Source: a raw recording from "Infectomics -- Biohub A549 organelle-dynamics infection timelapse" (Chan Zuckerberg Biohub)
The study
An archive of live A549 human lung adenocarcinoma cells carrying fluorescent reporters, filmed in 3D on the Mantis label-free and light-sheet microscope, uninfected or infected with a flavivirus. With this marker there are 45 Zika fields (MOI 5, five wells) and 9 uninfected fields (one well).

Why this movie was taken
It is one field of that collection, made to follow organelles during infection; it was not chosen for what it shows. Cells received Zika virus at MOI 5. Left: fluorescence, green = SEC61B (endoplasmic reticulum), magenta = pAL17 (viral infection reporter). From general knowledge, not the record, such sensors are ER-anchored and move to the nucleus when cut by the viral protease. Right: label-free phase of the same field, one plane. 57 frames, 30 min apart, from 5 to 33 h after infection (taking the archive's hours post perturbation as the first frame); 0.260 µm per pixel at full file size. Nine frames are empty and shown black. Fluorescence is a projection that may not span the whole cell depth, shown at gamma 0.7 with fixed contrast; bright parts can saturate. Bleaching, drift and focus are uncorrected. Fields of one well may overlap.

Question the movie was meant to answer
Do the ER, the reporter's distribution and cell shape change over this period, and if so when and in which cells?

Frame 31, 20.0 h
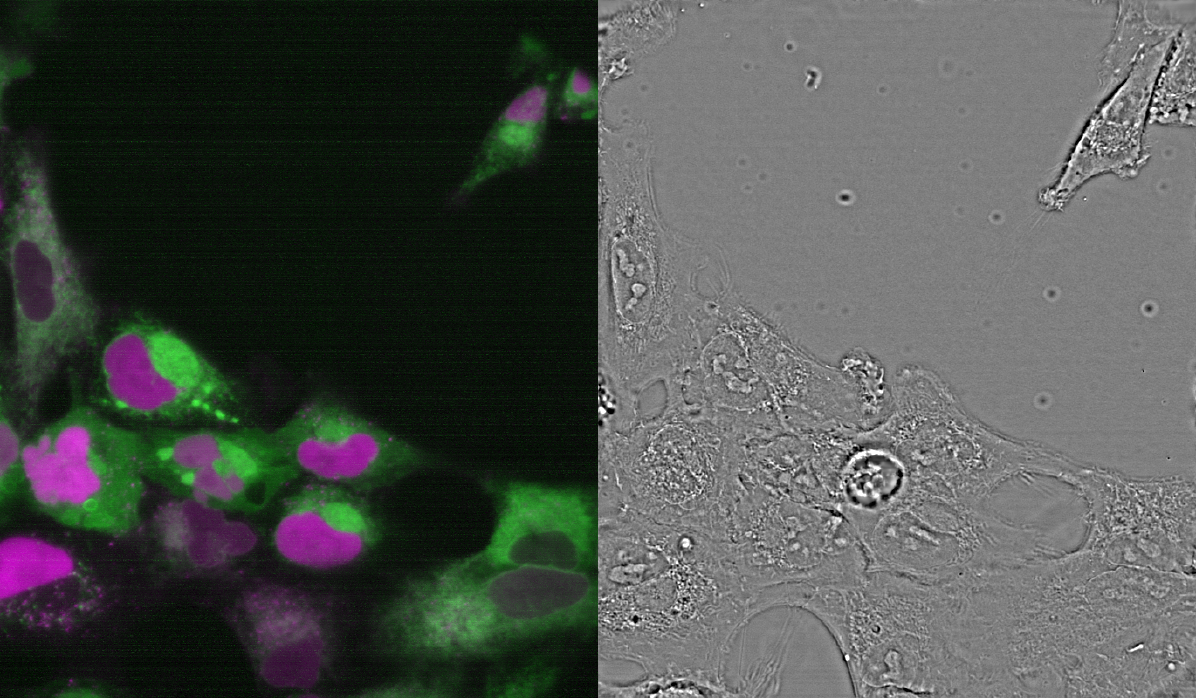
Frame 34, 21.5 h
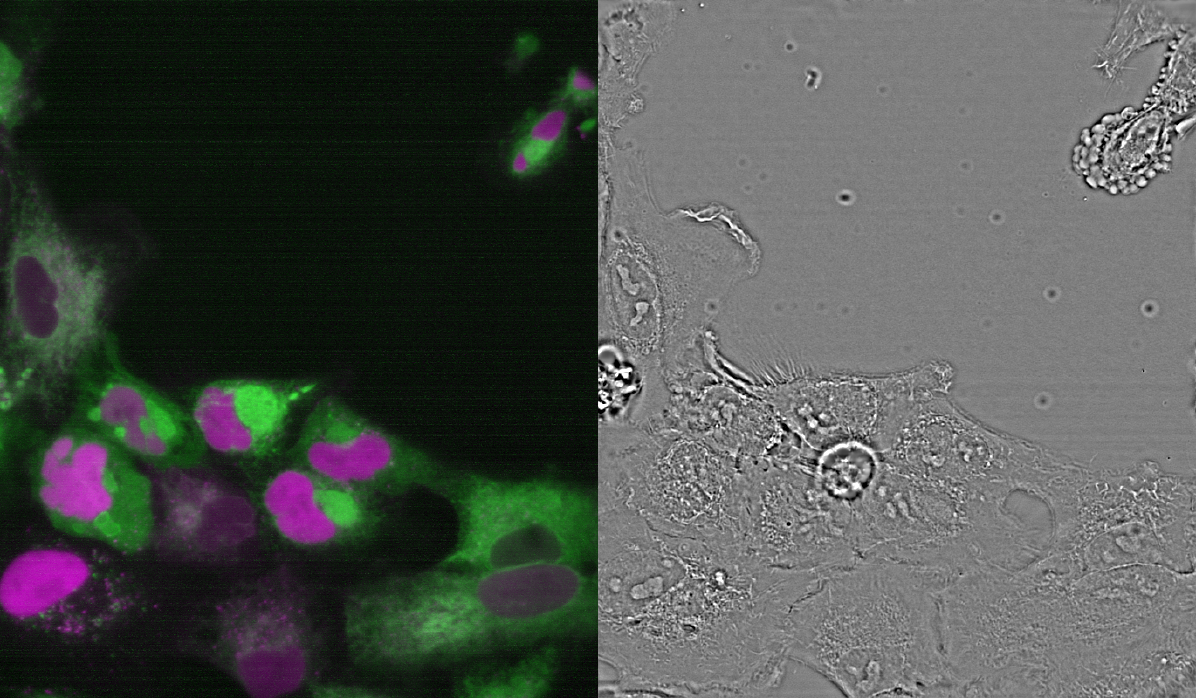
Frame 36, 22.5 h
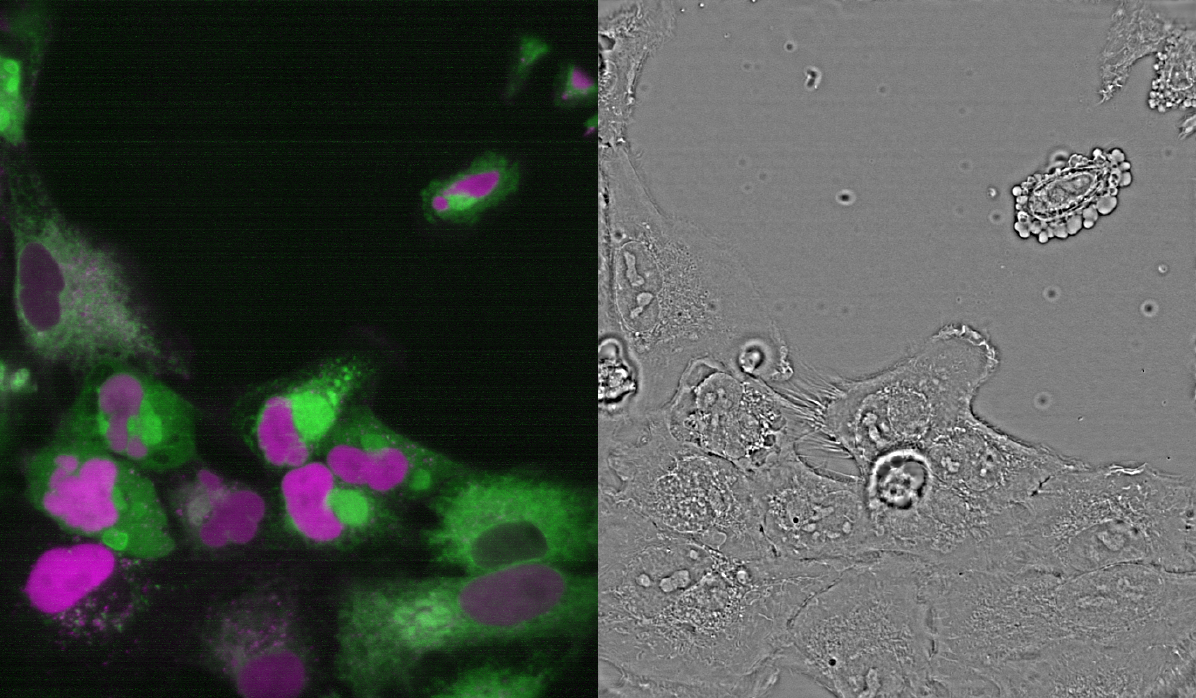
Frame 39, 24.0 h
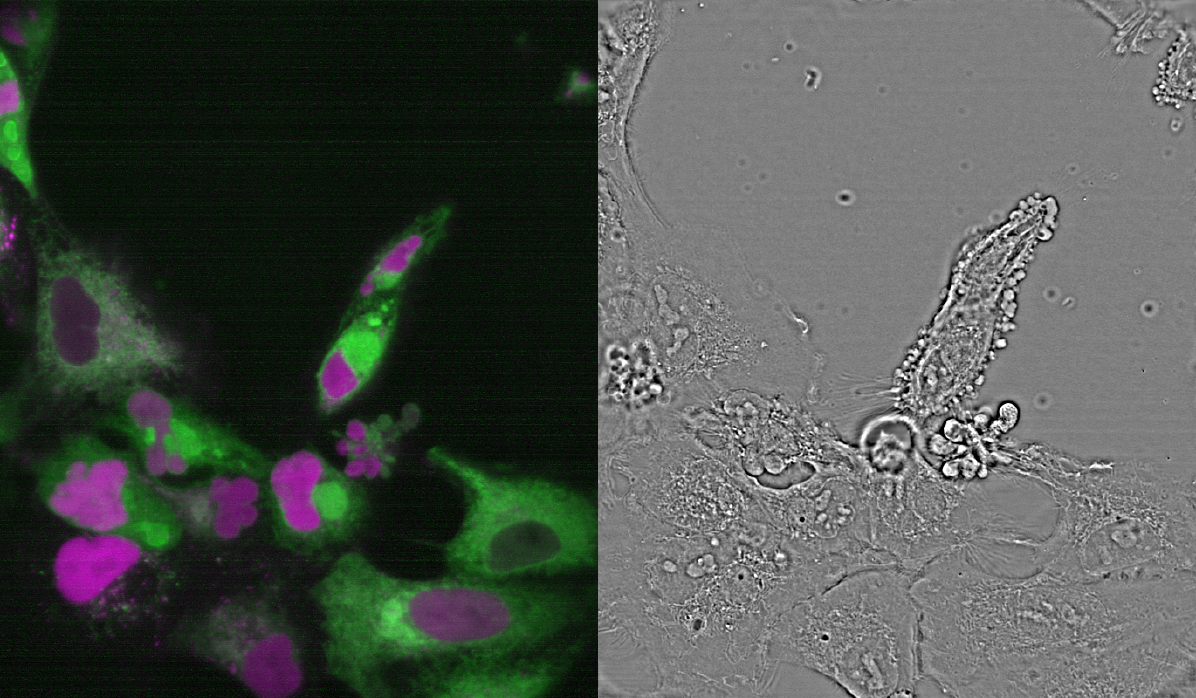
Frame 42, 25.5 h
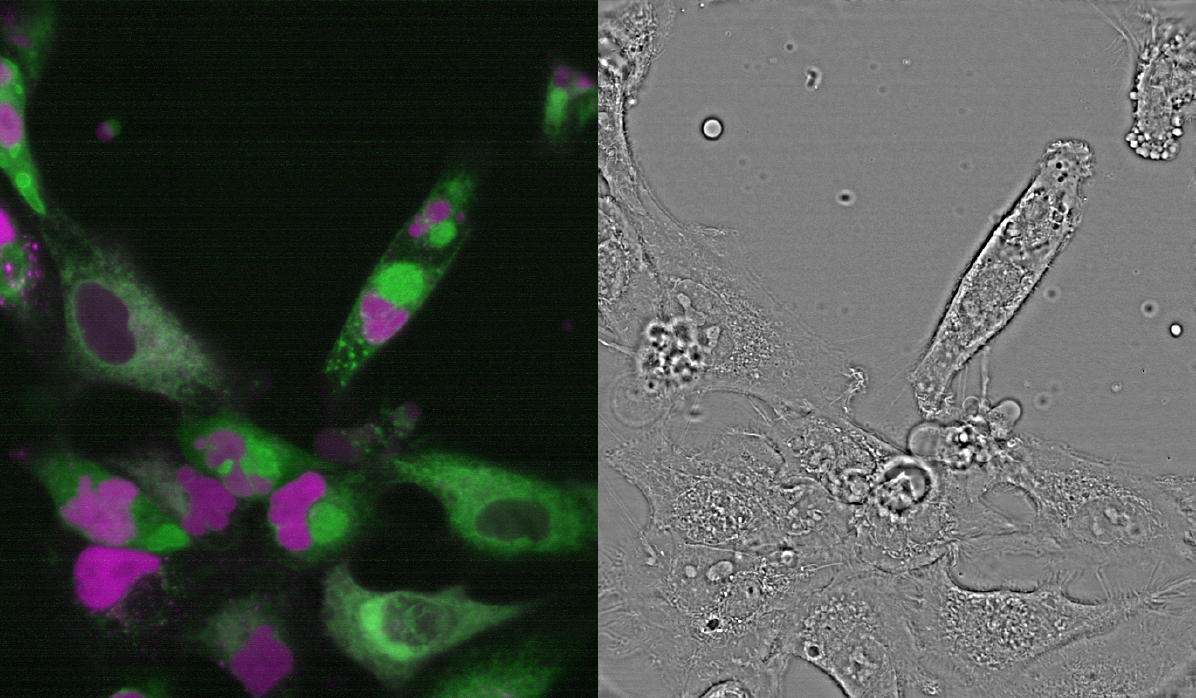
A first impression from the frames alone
A SEC61B ring seems to fill and become a dense ER body, echoing an earlier hollow-to-solid change in another cell. Seen: a thin, sharp SEC61B ring with a dimmer centre is present near the nucleus at 19-22.5 h. At the same place it looks brighter and filled by 23-24 h and is a compact bright mass at 25-27 h, then less prominent. Earlier, the left-hand pair's lower cell had a SEC61B-poor centre in its ER mass at 13-14.5 h that filled by about 15.5-16 h. The notes call the ring a vacuole or whorl and do not follow it into the mass. Inference: dense ER may assemble around a core such as the centrosome-Golgi or a vacuole, or a ring may collapse into stacked membrane. The two hollows differ in sharpness and size, so a common route is a guess.

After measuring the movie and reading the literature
Bright ER ring beside a dense body
In one Zika-infected cell a small bright ring of endoplasmic reticulum did not simply fill in: it lay beside a separate dense patch, and over about two to four hours the two came to look like one lump, although flattened images cannot prove that they fused; the hollow in the other cell was a soft gap that closed.

The decisive test, the z-stack, could not be run, and the ring event was seen in one cell only. Everything below is a reading of a projection at 30 min steps.

Zika gathers endoplasmic reticulum (ER) into dense bodies beside the nucleus. These are visible in 4 of 4 Zika movies viewed and were not recognised in the frames viewed of 2 overlapping uninfected fields, apart from bright clumps within debris-like or rounded objects. The first reader proposed that a SEC61B ring in one cell fills to become such a body, as a hollow in another cell did.

The ring is real: absent at 18.5 h, present at 19 h, up to about 4.4 µm long, rim 0.50-0.63 against interior 0.39-0.46, unsaturated, with a phase outline in some frames but not all. It holds no nuclear viral reporter. Its interior is not brighter than the cytoplasm on one side at 19-19.5 h, so a vacuole seen through ER above and below is not excluded.

It does not plainly fill in place. A separate patch lies beside it at 20-21 h, with a clear dip between them at 20.5 and 21 h. The patch has a bright edge by 22 h, one outline encloses both at 22.5 h, and there is a compact mass at 25-28 h. So the stated refutation is half met: two structures at first, apparently one later. Against true fusion, excess signal doubles and then falls rather than being conserved, and the object looks bilobed again at 28.5 h. A flattened view of two overlapping bodies could give the whole sequence.

The earlier hollow differs: soft-edged, no thin rim, core/mass 0.62-0.86, closed by about 17 h. A similar closing was measured in one A4 cell, with fluctuation; a B2 hollow persists. That is 2 closing cells and 1 not closing, chosen by eye; the measurement was not made in controls. It resembles the published toroidal Zika compartment (PMC8699624), but no centrosome or Golgi marker is present here, so the core-centred mechanism is untested.

For the ring, the best guess is a whorl-like ER shell on a body that coalesces with another. Oval Sec61-positive rings under ER stress (PMC8026990) and merging Zika ER clusters (PMC10754076) are both known. What remains as new is their apparent combination in one cell. A common hollow-to-solid route for both cells is not supported.

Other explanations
1. Ring and patch cross or overlap in projection without joining: 28%. For: projected data, moving cell, excess not conserved, bilobed at 48. Against: shared outline at 36 and compact mass at 41-47.
2. ER wrapped round a vacuole, lipid droplet or engulfed object: 20%. For: sharp rim; dark phase centre at 32; at frames 29-30 the interior (0.39-0.40) is no brighter than cytoplasm on the ring's right side (0.36-0.42). Against: at 31-32 the interior (0.44) exceeds that side (about 0.28-0.37). Light from above and below could fill a vacuole in projection, so this is weak evidence.
3. Focus, flattening or cell rotation alone: 9%. For: rim contrast varies (0.50 to 0.63). Against: neighbouring structures stay sharp.
4. Micronucleus or nuclear bleb: 3%. Reporter inside only 0.08-0.12.
Tag-driven stacking of ER cannot be separated from the whorl reading; rarity is no help, as only one ring was seen.

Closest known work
Nearest for the joining: PMC10754076 (opened): live super-resolution of Zika ER clusters that grow, merge and converge beside the nucleus in HeLa. Same: ER bodies that join. Differs: no bright-rimmed ring in the passages read.
Nearest for the ring: PMC8026990 (opened): thapsigargin gives oval Sec61-positive ER whorls up to 5 µm, emerging from condensed GFP-Sec61β. Same: shape, size, marker. Differs: drug, not virus.
Nearest for the soft hollow: PMC8699624 (opened): Zika compartment toroidal in 60% and spherical in 19% of infected SNB19 cells at 24 h, centrosome in the core. Differs: cell line; closing of one toroid is not followed in the passages read.
PMC7708840 (opened): Sec61β crescent round a dimmer region, fixed cells. PMC9640912 (opened): live protease reporter and rising perinuclear ER in dengue. PMC13517270, PMC5915449 (not opened; abstracts only).
Left as new: only that one whorl-like ring was seen beside, and then apparently part of, a dense ER body in a Zika-infected cell. Searches 26-28, 32-34 and 39 gave no match; that is not proof of absence.

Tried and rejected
Ring detector 1 gave no output. Versions 2 and 3 found the known ring but gave hundreds of hits above threshold in every movie, uninfected included (e.g. 219 and 279 hits above 0.15 in the two controls, 115-231 in the Zika movies), so they are not evidence in either direction. One control hit (fov1 frame 53) is a ring-like profile inside a rounded debris-like object, so small bright rings are not strictly confined to infected cells. Threshold segmentation could not separate ring from patch, and at 29-30 it also took in bright cytoplasm. The core tracker drifted at frames 23-24. Earlier wording that the interior is brighter than nearby cytoplasm throughout, that the dip is seen in all profiles, and that the patch is rimmed at 33 was too strong and is withdrawn.

